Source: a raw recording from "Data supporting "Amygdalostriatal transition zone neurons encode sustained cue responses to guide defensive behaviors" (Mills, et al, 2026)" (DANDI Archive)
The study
The authors image calcium in Drd1a- or Drd2-expressing neurons of the amygdalostriatal transition zone (ASt), between the amygdala and the tail of the striatum, in freely moving mice during a task with a reward tone and a shock tone, and ask how these neurons represent such cues and how this relates to defensive behaviour.

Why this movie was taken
It is one of many trials (imaged trial 18 of 30), not selected for its content. Male Drd2-Cre mouse J919 is an unpaired control: tones do not predict reward or shock. This is the counterpart of the reward tone. A head-mounted one-photon Miniscope films an unnamed calcium indicator that brightens with activity. Left: fluorescence, mostly out-of-focus glow. Right: local change from each pixel's 30th-percentile baseline, smoothed, diffuse background subtracted; active cells are bright spots, paired light and dark edges residual motion. The clip runs 0 to 27.87 s in 139 frames (about 0.2 s apart, 3 raw frames averaged), cropped and motion-corrected. Tone starts at 8.7 s, nominally 10 s long. Shock or reward deliveries are not logged; no reward-port entry was detected; tracked body speed was near zero throughout. Scale unknown; orientation may be rotated or mirrored.

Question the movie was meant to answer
Does local calcium activity in Drd2 neurons change around an unpaired tone, and if so where and when?

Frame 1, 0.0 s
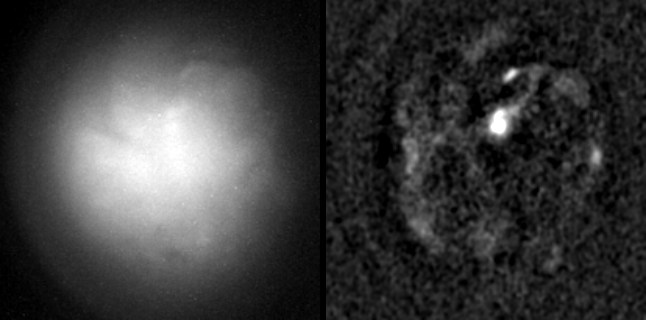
The cells here are Drd2-expressing neurons of the amygdalostriatal transition zone. Most are probably striatal-type spiny projection neurons, although a Drd2-Cre line can also include some cholinergic interneurons. In striatum generally, spiny neurons rest at very negative potentials and fire sparsely when excitatory inputs from cortex, thalamus or amygdala converge. D2 receptors couple to Gi and tend to lower their excitability when dopamine rises. Spiking opens voltage-gated calcium channels, so the indicator reports firing indirectly, with a decay that outlasts the spikes. The trial probes whether a tone that predicts nothing still recruits these cells in a nearly motionless mouse.

The population is already active, but sparsely, 8.7 s before the tone. One compact, two-lobed source is far above its own baseline, and is either one neuron or two touching or overlapping ones. A smaller elongated source nearby and a weaker one toward the edge of the tissue are also raised. This activity cannot be a response to the coming tone, so it is ongoing firing or calcium still decaying from earlier firing. On the opposite side, a broad hazy crescent with a dark outer flank fits tissue that starts slightly displaced, although active neuropil could add to it. The faint curved band beside the main source could be a process, a vessel border or residual motion. The diffuse raw glow, from neuropil and out-of-focus cells, hides individual somata.

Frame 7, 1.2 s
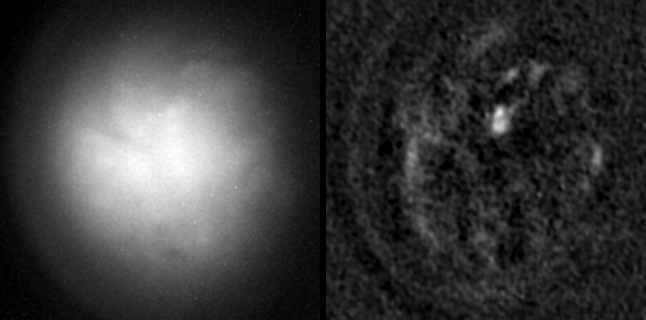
The brightest Drd2 source is recovering from activity that peaked before or at the start of the clip. Its signal falls steadily over 1.2 s with no rebound, which favours decay from earlier firing over sustained strong firing. Underneath, pumps and exchangers are probably clearing calcium from the cytosol while the indicator releases its bound calcium, so spiking may have slowed or stopped well before the signal fades.

The two lobes do not decay equally: the initially stronger one drops further, leaving them nearly matched. That fits two neighbouring neurons with different recent firing, though two parts of one cell or overlapping out-of-focus light remain possible. The smaller elongated source also dims, while the source near the tissue edge changes less.

The curved band fades beside the main source, as a process of an active cell might, but broader faint patches fade too, so a small tissue or focus shift could contribute. No new source clearly switches on, so the pre-tone baseline is itself falling.

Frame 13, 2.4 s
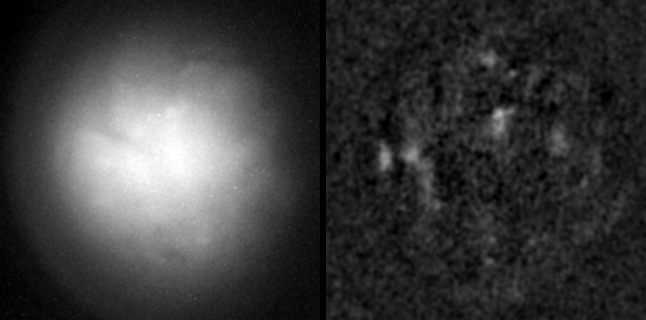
A second set of Drd2 sources rises more than 6 s before the tone, as the first set recovers. Between 2.0 and 2.4 s, a narrow spot switches on from baseline on the opposite side of the field from the old edge source. The spot and trailing streak just inward of it are mostly not new: they emerge from the hazy crescent, which was already raised, as the haze around them fades. By 2.4 s, two weaker spots also appear, one between the main source and the old edge source and one at the field's periphery. A rise within about 0.4 s fits brief spiking with rapid calcium entry, and near-coincident onsets could reflect shared excitatory input.

Brain movement or a focus shift is a real alternative, because the crescent reshapes and the tissue shifts slightly just as the spots appear, and a still body does not exclude small head movements. Persistence and slow decay would favour firing.

The main source keeps fading, now more in its lower lobe, while the elongated and edge sources nearly reach baseline. The pre-tone baseline therefore fluctuates rather than simply falling, which any tone response must exceed.

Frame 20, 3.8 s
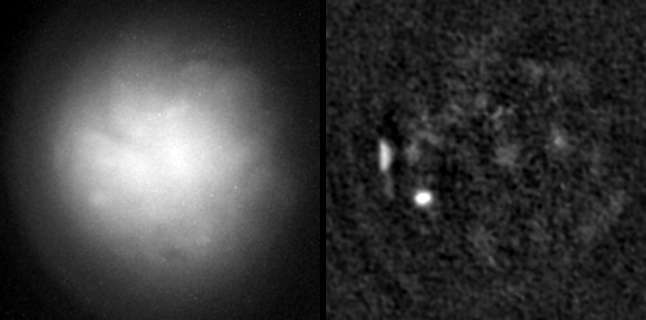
One Drd2 neuron probably fires a burst here, about 5 s before the tone. A compact source, absent at 3.4 s, appears near the far end of the fading streak at 3.6 s and is the brightest in the field by 3.8 s. It is also faintly visible in the raw fluorescence, and its round, isolated shape without a matching dark edge favours calcium entry in a cell body over motion. It is still rising, so successive spikes may be adding calcium, or the indicator may be lagging a brief burst.

The inner spot and streak fade with the rest of the crescent, while the narrow outer source strengthens until about 3.4 s, then holds. They are therefore probably separate, with only the outer one newly active. Its narrow, tailed form and dark flank leave a displaced tissue or vessel border possible alongside sustained firing.

The main source briefly spreads into a diffuse patch beside a darkening area, probably partly tissue or focus shift, then nearly fades.

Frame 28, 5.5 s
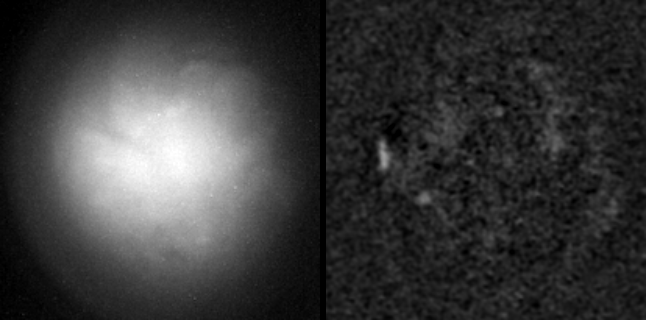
The neuron that probably burst is now recovering, which supports a brief calcium transient over a lasting tissue shift. Its compact signal stays near maximum until 4.0 s, falls clearly by 4.4 s and is only a faint spot by 5.3–5.5 s, while its position barely changes. The rise took a few tenths of a second and the decay more than a second, as expected when spikes stop and calcium is pumped out while the indicator unbinds. Its raw-fluorescence spot also disappears.

The narrow outer source fades more slowly and is the strongest left at 5.5 s. Sustained or repeated firing could hold it up, but its elongated shape and shrinking dark flank keep a displaced border plausible.

A broad patch between these sources and the field centre strengthens to about 4.4 s, then disperses. Neuropil or deeper cells could contribute, as could a focus shift; a small spot nearby briefly stands out, too weakly to call firing. The population is quieter about 3 s before the tone.

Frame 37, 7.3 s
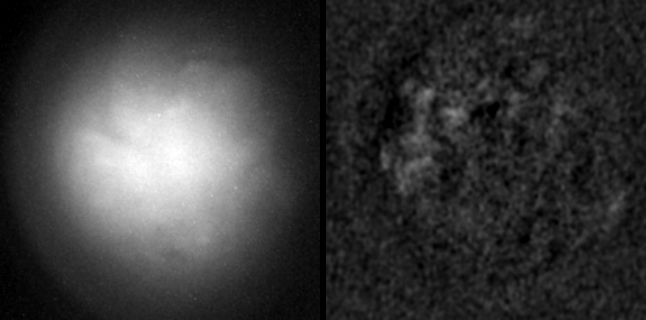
The Drd2 population quietens further before the tone, then the tissue probably moves. Both compact spots left at 5.5 s return to near baseline, one between 5.7 and 6.1 s and the other by about 6.5 s. The neuron that probably burst has therefore recovered, as expected if spiking stopped and calcium was cleared.

The narrow outer source keeps weakening. Just inward of it, a broader patch emerges by 6.1 s and holds until 6.9 s. That persistence could reflect modest firing in a deeper cell or in neuropil, but the patch lies beside the suspected displaced border, so slow tissue drift fits too.

Between 6.9 and 7.3 s, irregular patches brighten across this side of the field while a sharp dark patch opens nearer the centre, and the dark cleft in the raw tissue stands out more clearly. Such paired changes favour a brain or focus shift over a shared burst of firing. Either way, this starts more than a second before the tone, so it is not a tone response, though it could contaminate one.

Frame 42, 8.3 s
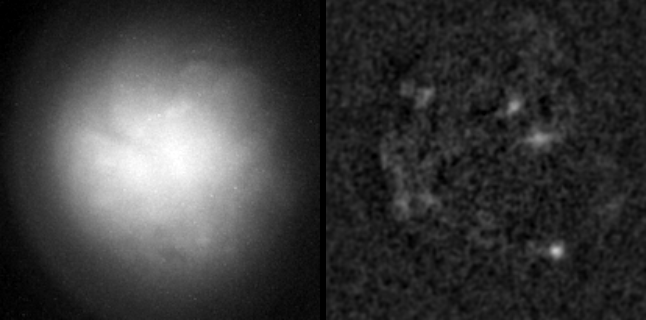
At least two Drd2 sources probably begin firing just before the tone, as the tissue shift reverses. The paired bright patches and dark area strengthen to about 7.5–7.7 s, then fade together by 8.1 s, supporting transient brain or focus movement over a shared burst.

A compact source near the far periphery is faint at 8.1 s and the brightest in the field by 8.3 s, while an elongated one nearer the centre appears within that same 0.2 s. Both stand apart, without matching dark flanks, as the motion pattern subsides, which favours spike-driven calcium entry. Their near-coincident onset could reflect shared excitatory input or chance.

A third spot grows from the dark area's rim from about 7.7 s and outlasts most of that dark signal, so it may be a neuron, though residual displacement remains possible.

These rises precede the 8.7 s tone, but their slow calcium decay could carry into it and mimic a response.

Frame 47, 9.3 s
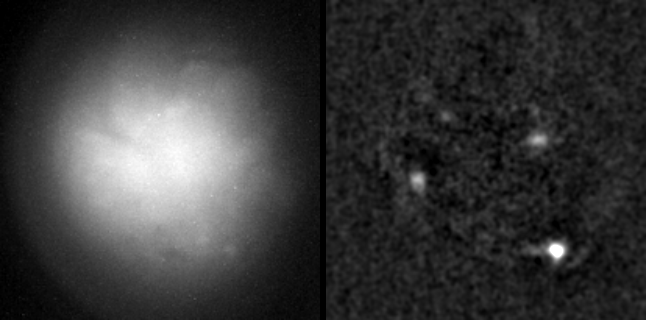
One Drd2 neuron fires strongly across tone onset, but its activity began beforehand. The compact peripheral source climbs steeply from 8.3 to 8.7 s, with a matching spot emerging in the raw fluorescence. There, where the signal does not saturate, its rise slows after 8.7 s and it levels off around 8.9–9.3 s, so the tone adds no visible extra drive. The short streak beside it could be a dendrite or a neighbouring cell. The elongated source peaks around 8.5–8.7 s and then declines through the tone's first 0.6 s, so the tone does not visibly sustain it. The third spot fades by 9.1 s, leaving its identity uncertain.

The first candidate single-cell response is a compact source on the opposite side, clear at 9.3 s. Auditory thalamus directly excites neurons of this zone in slices (PMC13684785), so the tone could trigger spikes here. However, a start roughly 0.4–0.6 s after onset is late for a direct volley, and spontaneous firing is equally possible in one trial.

The diffuse glow from neuropil and out-of-focus cells also starts to dim within about 0.2 s of tone onset and is down about 1.4% by 9.3 s. Reduced firing across the population could explain this, but so could a focus, blood or illumination change.

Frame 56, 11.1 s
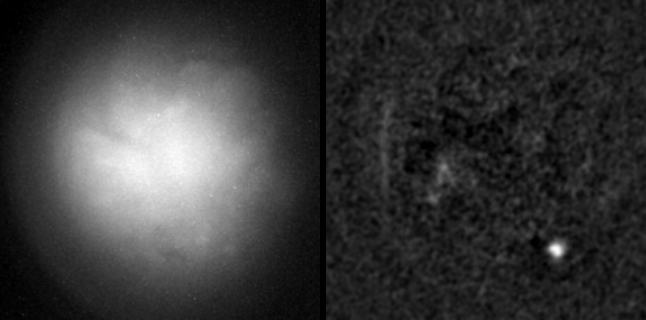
The Drd2 neuron that was the tone-response candidate recovers while the tone is still nominally on, so any response was brief. Its signal peaks near 9.3–9.5 s, halves by about 10.0 s and is almost gone by 10.5 s, without moving appreciably. This compact transient fits a few spikes followed by calcium clearance, but one trial cannot separate a tone-evoked burst from the similar pre-tone events.

The elongated source declines to near baseline by 10.9 s. The peripheral neuron stays the strongest, but it has already been falling since about 9.3 s and has lost nearly half its signal by 11.1 s, so spiking probably slowed within the tone's first second. The streak beside it fades first, by about 10.1 s, as a thin dendrite might, or a separate, less active cell.

The diffuse glow dims further, to about 2.5% below its pre-tone level by 10.7 s, the largest sustained fall so far. Less activity in neuropil and out-of-focus Drd2 cells is possible. The fall lacks a matching sideways shift or loss of sharpness, but illumination, blood absorption or slight defocus could contribute. At 10.9–11.1 s, an irregular two-part patch and a long, faint line near the tissue edge appear with patchy darkening as the tissue begins to shift, so movement is likelier there than new firing. No widespread brightening follows the tone.

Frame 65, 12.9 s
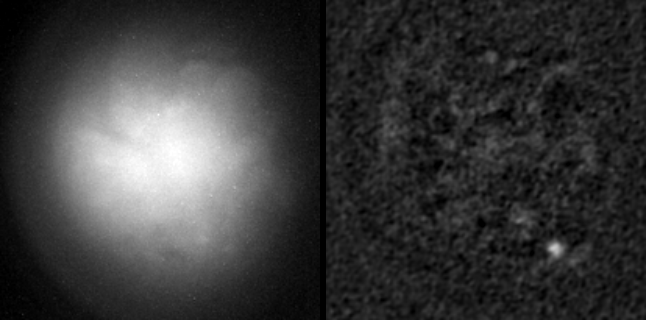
Two more Drd2 neurons probably fire briefly about 3 s into the tone. Both compact sources are faint at 11.7 s and clear by 12.1 s; they dim by 12.5 s, and by 12.9 s one is weak and the other is lost in the background. Their fixed positions and rise-then-decay favour a few spikes followed by calcium clearance, although a dark patch near the inner one leaves some room for movement. The near-coincident timing could reflect shared input. However, the long delay from tone onset argues against a direct onset response, and similar pairs arose before the tone.

The peripheral neuron keeps dimming but is still the strongest at 12.9 s. Its decline is much slower than these brief transients, so low-rate firing may continue, or a larger calcium load may be taking longer to clear.

The diffuse glow stays about 2% below its pre-tone level until about 12.3 s, then recovers to within 1% by 12.9 s, so whatever dimmed it was transient although the tone nominally continues. The tissue shifts as it recovers, so movement may help. At 12.9 s, a faint patch and streak beside the peripheral neuron appear as the background turns streaky, so new firing there is uncertain.

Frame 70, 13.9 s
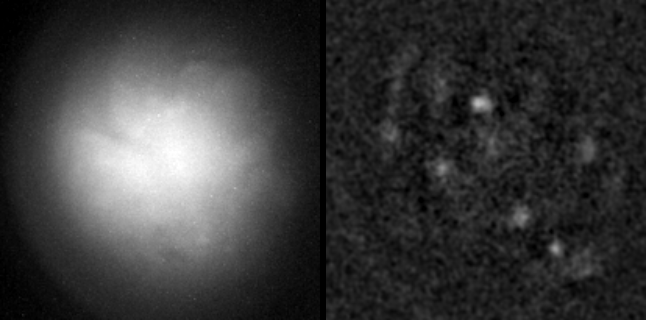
About 4–5 s into the tone, several Drd2 neurons probably fire in a staggered cluster, the densest activity since the tone began. The faint patch beside the peripheral neuron strengthens by 13.1 s, so it now looks like a firing cell. A source on the same side of the field follows at 13.1 s, an elongated one across the centre at 13.3 s, and a fourth, faint at 13.7 s, is the brightest at 13.9 s. The first three are already fading in place without clear matching dark flanks, which favours spike-driven calcium entry and clearance over motion.

Onsets spread over nearly a second suggest loosely shared excitatory input or coincidence rather than one synchronous volley. The delay again argues against a tone-onset response, though a late effect of the tone remains possible.

A thin line near the tissue edge appears and fades, leaving a spot at one end. It could be an active dendrite, but a displaced vessel border is equally plausible. The original peripheral neuron continues recovering.

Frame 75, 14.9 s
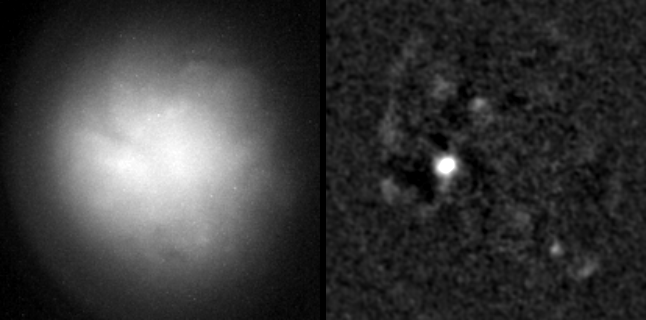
One Drd2 neuron fires a strong burst 5 to 6 s into the tone, while the earlier cluster recovers. Its compact signal rises steeply from 13.9 to 14.5 s, peaks near 14.7 s and still saturates the display at 14.9 s, with a matching spot in the raw fluorescence. Rapid calcium entry from repeated spikes best explains this. It grows out of the cluster's elongated central source, with its centre displaced by only about a third of the bright spot's width, so the same neuron may have fired weakly and then burst, or a close neighbour took over. Faint extensions appear on both sides by 14.3 s and then weaken while the central spot stays bright. They could be dendrites clearing calcium faster than the soma, or neuropil.

The dark area beside it was already present at 13.3 s and deepens with the burst. It may partly reflect background subtraction around a bright cell. However, it lies on one side only, and the sharper raw cleft and a new patch beyond it at 14.9 s suggest tissue movement too.

The previous brightest source peaks at about 14.1 s, then fades in place, supporting a brief calcium transient. Other cluster members approach baseline. One neuron's late burst argues against synchronous recruitment or a direct onset response.

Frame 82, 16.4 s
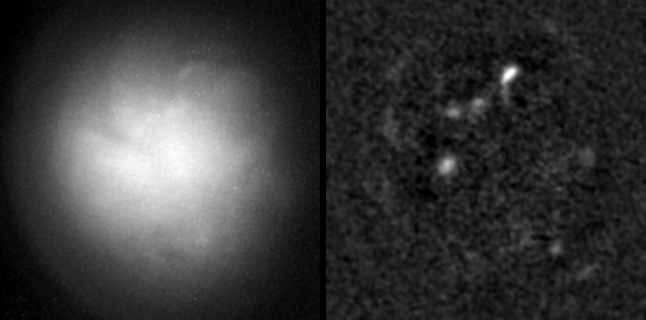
The neuron that burst 5 to 6 s into the tone is now recovering. Its signal falls steadily in place from about 14.9 s, by roughly half within a second, to a modest spot by 16.4 s, as expected if spiking slowed and calcium was cleared. The adjacent dark area returns to its earlier depth by 15.8 s, in step with the cell, so its timing cannot separate background subtraction from tissue movement, although its one-sided position still fits movement.

About 7.5 s into the tone, another group of Drd2 sources probably becomes active. A narrow, tailed source is faint at 16.2 s and the brightest by 16.4 s, a previously fading spot re-brightens, and a third appears beside it. The tailed source lies where the small elongated source glowed at 0 s, so the same neuron has probably fired again. Rapid calcium entry driven by shared excitatory input could explain the group. The three lie roughly along one line, a curved border sharpens in the raw tissue nearby and some darkening returns, so displacement may contribute, but the tissue shifts too little to explain a rise this large in the tailed source.

The long-active peripheral neuron remains faintly raised. The late timing again argues against a tone-onset response.

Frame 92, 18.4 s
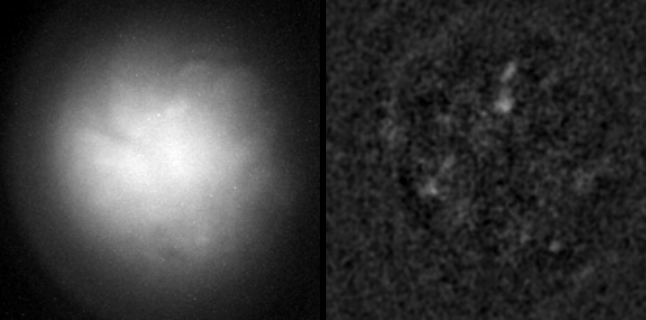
The Drd2 population quietens toward the tone's nominal end, with only two weak new candidates for firing. The narrow, tailed source stays very bright until about 16.8 s, then dims in place over more than a second. That persistence and gradual decay favour spike-driven calcium entry followed by clearance over displacement. Its two weaker companions fade sooner, mostly by 17.0 s, so brief shared drive remains possible but movement is not excluded.

The neuron that burst 5 to 6 s into the tone loses only about a fifth of its signal between 16.4 and 17.0 s, then fades faster and has little compact signal by about 17.8 s, perhaps because low-rate firing had been slowing its recovery.

A thin line near the tissue edge reappears around 16.8–17.4 s and then fades, which fits a shifting border better than new firing.

By 18.4 s, one spot appears at the end of the tailed source's streak and another near the recovered neuron. Both could be neighbours starting to fire, but the first lies almost where a dark patch sat at 17.8 s, so movement could contribute. Both precede the expected tone offset at 18.7 s.

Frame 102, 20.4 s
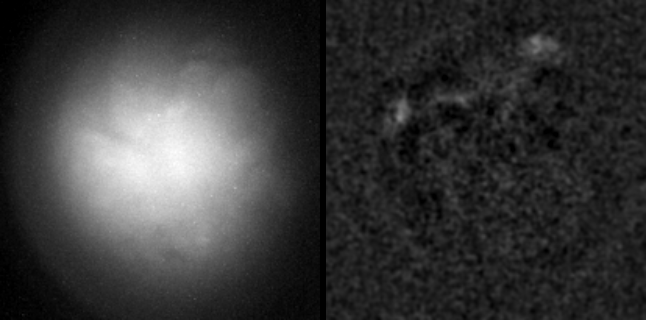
The Drd2 population shows no clear burst at the expected tone offset (18.7 s). Activity already present before then mostly subsides, as expected if spiking stops and calcium is cleared. The two aligned spots hold until about 19.0 s; the outer one then fades first, while the inner one stays compact to 19.4 s and is nearly gone by 20.0 s. That gradual, in-place decay favours a firing neuron, with the outer spot as a neighbour or a process. The streaked source across the field fades gradually between 18.6 and 19.6 s while the tissue holds still, so calcium clearance explains it without movement. A weak patch on the far side brightens slightly around offset, too little to call a response.

The diffuse glow dips by about 1.5% between 19.0 and 20.0 s and has mostly recovered by 20.4 s. It could reflect quieter neuropil and out-of-focus cells, but an optical or blood-related change is not excluded.

From about 19.8 s a broad patch grows near the tissue edge while the tissue is still steady and the surrounding glow is low, which makes activity in deeper cells or neuropil plausible, with a local focus change as the alternative. By 20.4 s a narrow spot and a thin curved line appear, bordered by darkening, as a small shift begins. The line fits a displaced border, whereas the narrow spot could be a neuron starting to fire; slow decay in place would support that.

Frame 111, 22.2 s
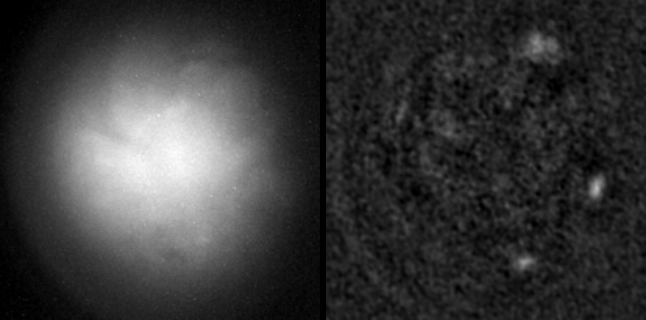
Two Drd2 neurons probably fire in sequence about 2 s after the expected tone offset. One compact source is faint at 20.6 s, the brightest in the field by 21.0 s, then dims in place to a weak spot by 22.2 s, as expected of a short burst followed by calcium clearance. The streak beside it is almost gone by 21.6 s, ahead of the main spot, so it could be a thin dendrite or a weaker neighbour. The second, more peripheral source is faint by 20.8–21.0 s, strong from 21.4 to 21.8 s and only slightly dimmer by 22.2 s, so its spiking may have lasted longer. Their staggered, delayed onsets argue against a direct offset response.

The narrow spot peaks near 20.6–20.8 s and fades in place over more than a second, which now favours a firing neuron. The curved line disappears sooner, as a shifting border might. The broad patch near the tissue edge outlasts the line and even strengthens slightly by 22.2 s, which supports deeper cells or neuropil, though a lasting focus change remains possible.

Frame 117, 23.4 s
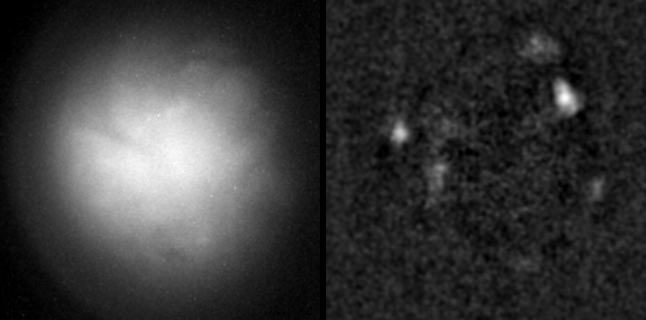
Two Drd2 neurons on opposite sides of the field probably start firing together more than 4 s after the expected tone offset. Both are near baseline at 22.8 s, clear at 23.0 s and bright by 23.2 s. The larger, elongated one is still rising at 23.4 s, so spikes may still be adding calcium, while the compact one has levelled off or begun to dim, which suggests a shorter burst. A third, streaked source follows, faint at 23.2 s and clear at 23.4 s. Shared excitatory input could explain the close timing, but so could chance. A small dark flank by the compact source and a sharper raw cleft leave room for movement, though the larger source is too compact and bright for movement alone to be likely.

The two earlier sources decay in place, one almost to baseline, as expected when firing stops and calcium is cleared. The broad patch near the tissue edge fades only slowly, without moving, so slow neuropil or deep-cell activity and a lasting focus shift both remain possible.

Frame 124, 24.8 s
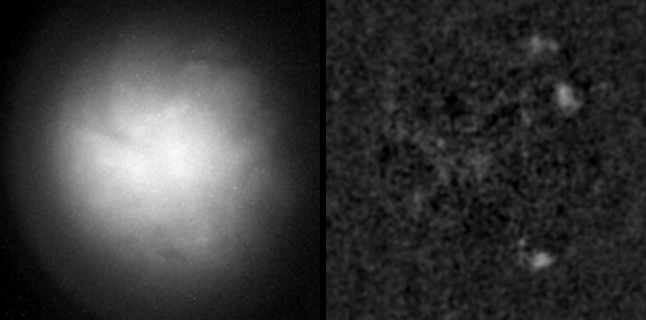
Three Drd2 sources that became active around 23.0–23.4 s now recover at different rates, which supports separate calcium transients over one shared tissue shift. The compact source dims in place from 23.6 s and is nearly lost by 24.6 s. The streaked one peaks at 23.6 s and falls to a faint trace by 24.4 s, so it probably fired only briefly, although its hazy shape still allows some movement. The elongated source stays very bright until about 23.8 s, then declines slowly and remains clear at 24.8 s. More spikes, and so a larger calcium load, could explain its longer recovery, as could continuing low-rate firing.

Another compact source is faint at 24.6 s and clear by 24.8 s, probably a neuron starting to fire. It lies close to the faint remnant of an earlier source, so it could be a neighbour or renewed firing. About 6 s after expected tone offset, it looks like more of the ongoing sparse activity.

The broad patch near the tissue edge keeps shrinking in place, its origin still unresolved.

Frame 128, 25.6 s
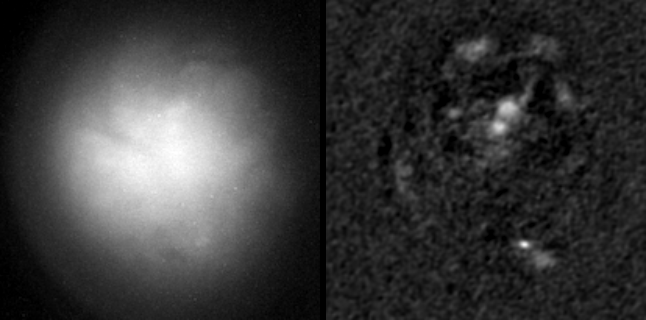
Two adjacent Drd2 sources near the field centre probably start firing together almost 7 s after the expected tone offset. Both are near baseline at 25.2 s, visible at 25.4 s and bright at 25.6 s, as expected of rapid calcium entry. The inner one lies where the brightest source of the trial's start sat, and the outer one where a spot rose just before tone offset, so known cells have probably fired again rather than new ones joining. Shared excitatory input could drive two neighbours. A streak, a thin curved line and dark areas appear around them as the raw tissue border sharpens, so movement contributes at least to the surroundings. However, both sources start to rise before that shift, which favours firing.

On the opposite side, the compact source that was clear at 24.8 s already dims, while a small spot beside it brightens steadily to 25.6 s. Their opposite courses suggest two neurons rather than one. The elongated source keeps recovering.

A second broad patch near the tissue edge, beside the older fading one, emerges at 25.0 s and strengthens. It precedes the sharper distortion, so deep-cell or neuropil activity is possible, though slow drift is not excluded.

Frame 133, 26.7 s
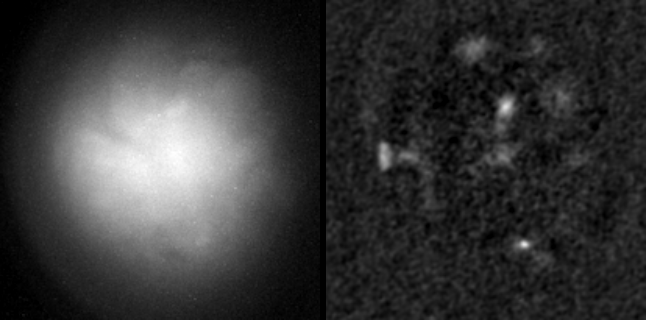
Separate Drd2 neurons probably account for the two central sources, because they recover differently. The inner one fades in place from about 25.9 s and is weak by 26.7 s, while the other stays bright and dims only slightly, as expected if it fired more or is still firing. The streak and curved line beside them are nearly gone by 26.3 s, so the surrounding displacement subsides while this signal persists, favouring spike-driven calcium entry. A third source joins the line at 25.9 s, peaks near 26.1 s and fades, which fits a brief transient, possibly with shared input.

Across the field, a narrow two-part source appears at 26.3 s and strengthens to 26.7 s. Its outer part returns to exactly where the narrow outer source rose at about 2.4 s, with the inner spot and streak beside it again. It keeps growing as the tissue moves back, and the larger tissue shift before the tone did not light it up, so repeated firing of one neuron is likelier than a shifting border, although the hazy inner part could still be displaced tissue.

The small spot that had been brightening stays strong as its neighbour fades, supporting two neurons. The second broad patch near the tissue edge persists, so slow neuropil or deep-cell activity remains possible. About 8 s after expected tone offset, sparse activity continues.

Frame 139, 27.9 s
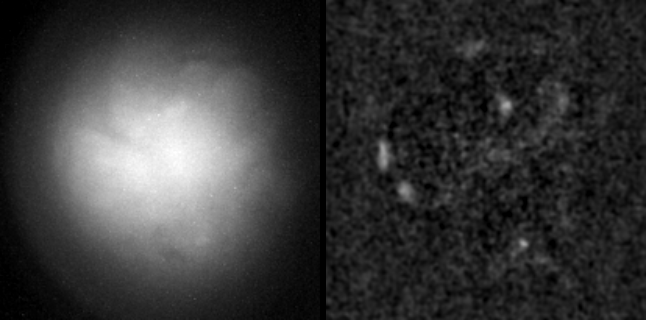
The Drd2 population ends the trial mostly in recovery, with one new neuron probably firing about 9 s after the expected tone offset. The central source and the small spot across the field dim in place over more than a second, as expected when spiking slows and calcium is cleared.

In the two-part source, the inner part is nearly gone by 27.3 s while the narrow outer part peaks near 27.1 s and then dims slowly, which supports firing in the outer part. A compact source beside it is faint at 27.3 s, peaks near 27.7 s and dims slightly by 27.9 s. Rapid calcium entry fits, but a brief curved line beside it leaves room for movement.

A round, hazy patch swells to about 27.1 s over the site of the recovering elongated source and then fades, so it may be renewed weak firing there or an out-of-focus neuron.

Across this trial, sparse, staggered activity occurs in compact sources before, during and after the tone, with no clear group of them locked to it. The diffuse glow is the exception, dipping briefly after tone onset and again after expected offset, from a cause this movie cannot settle. One trial cannot exclude a weak or single-cell effect.

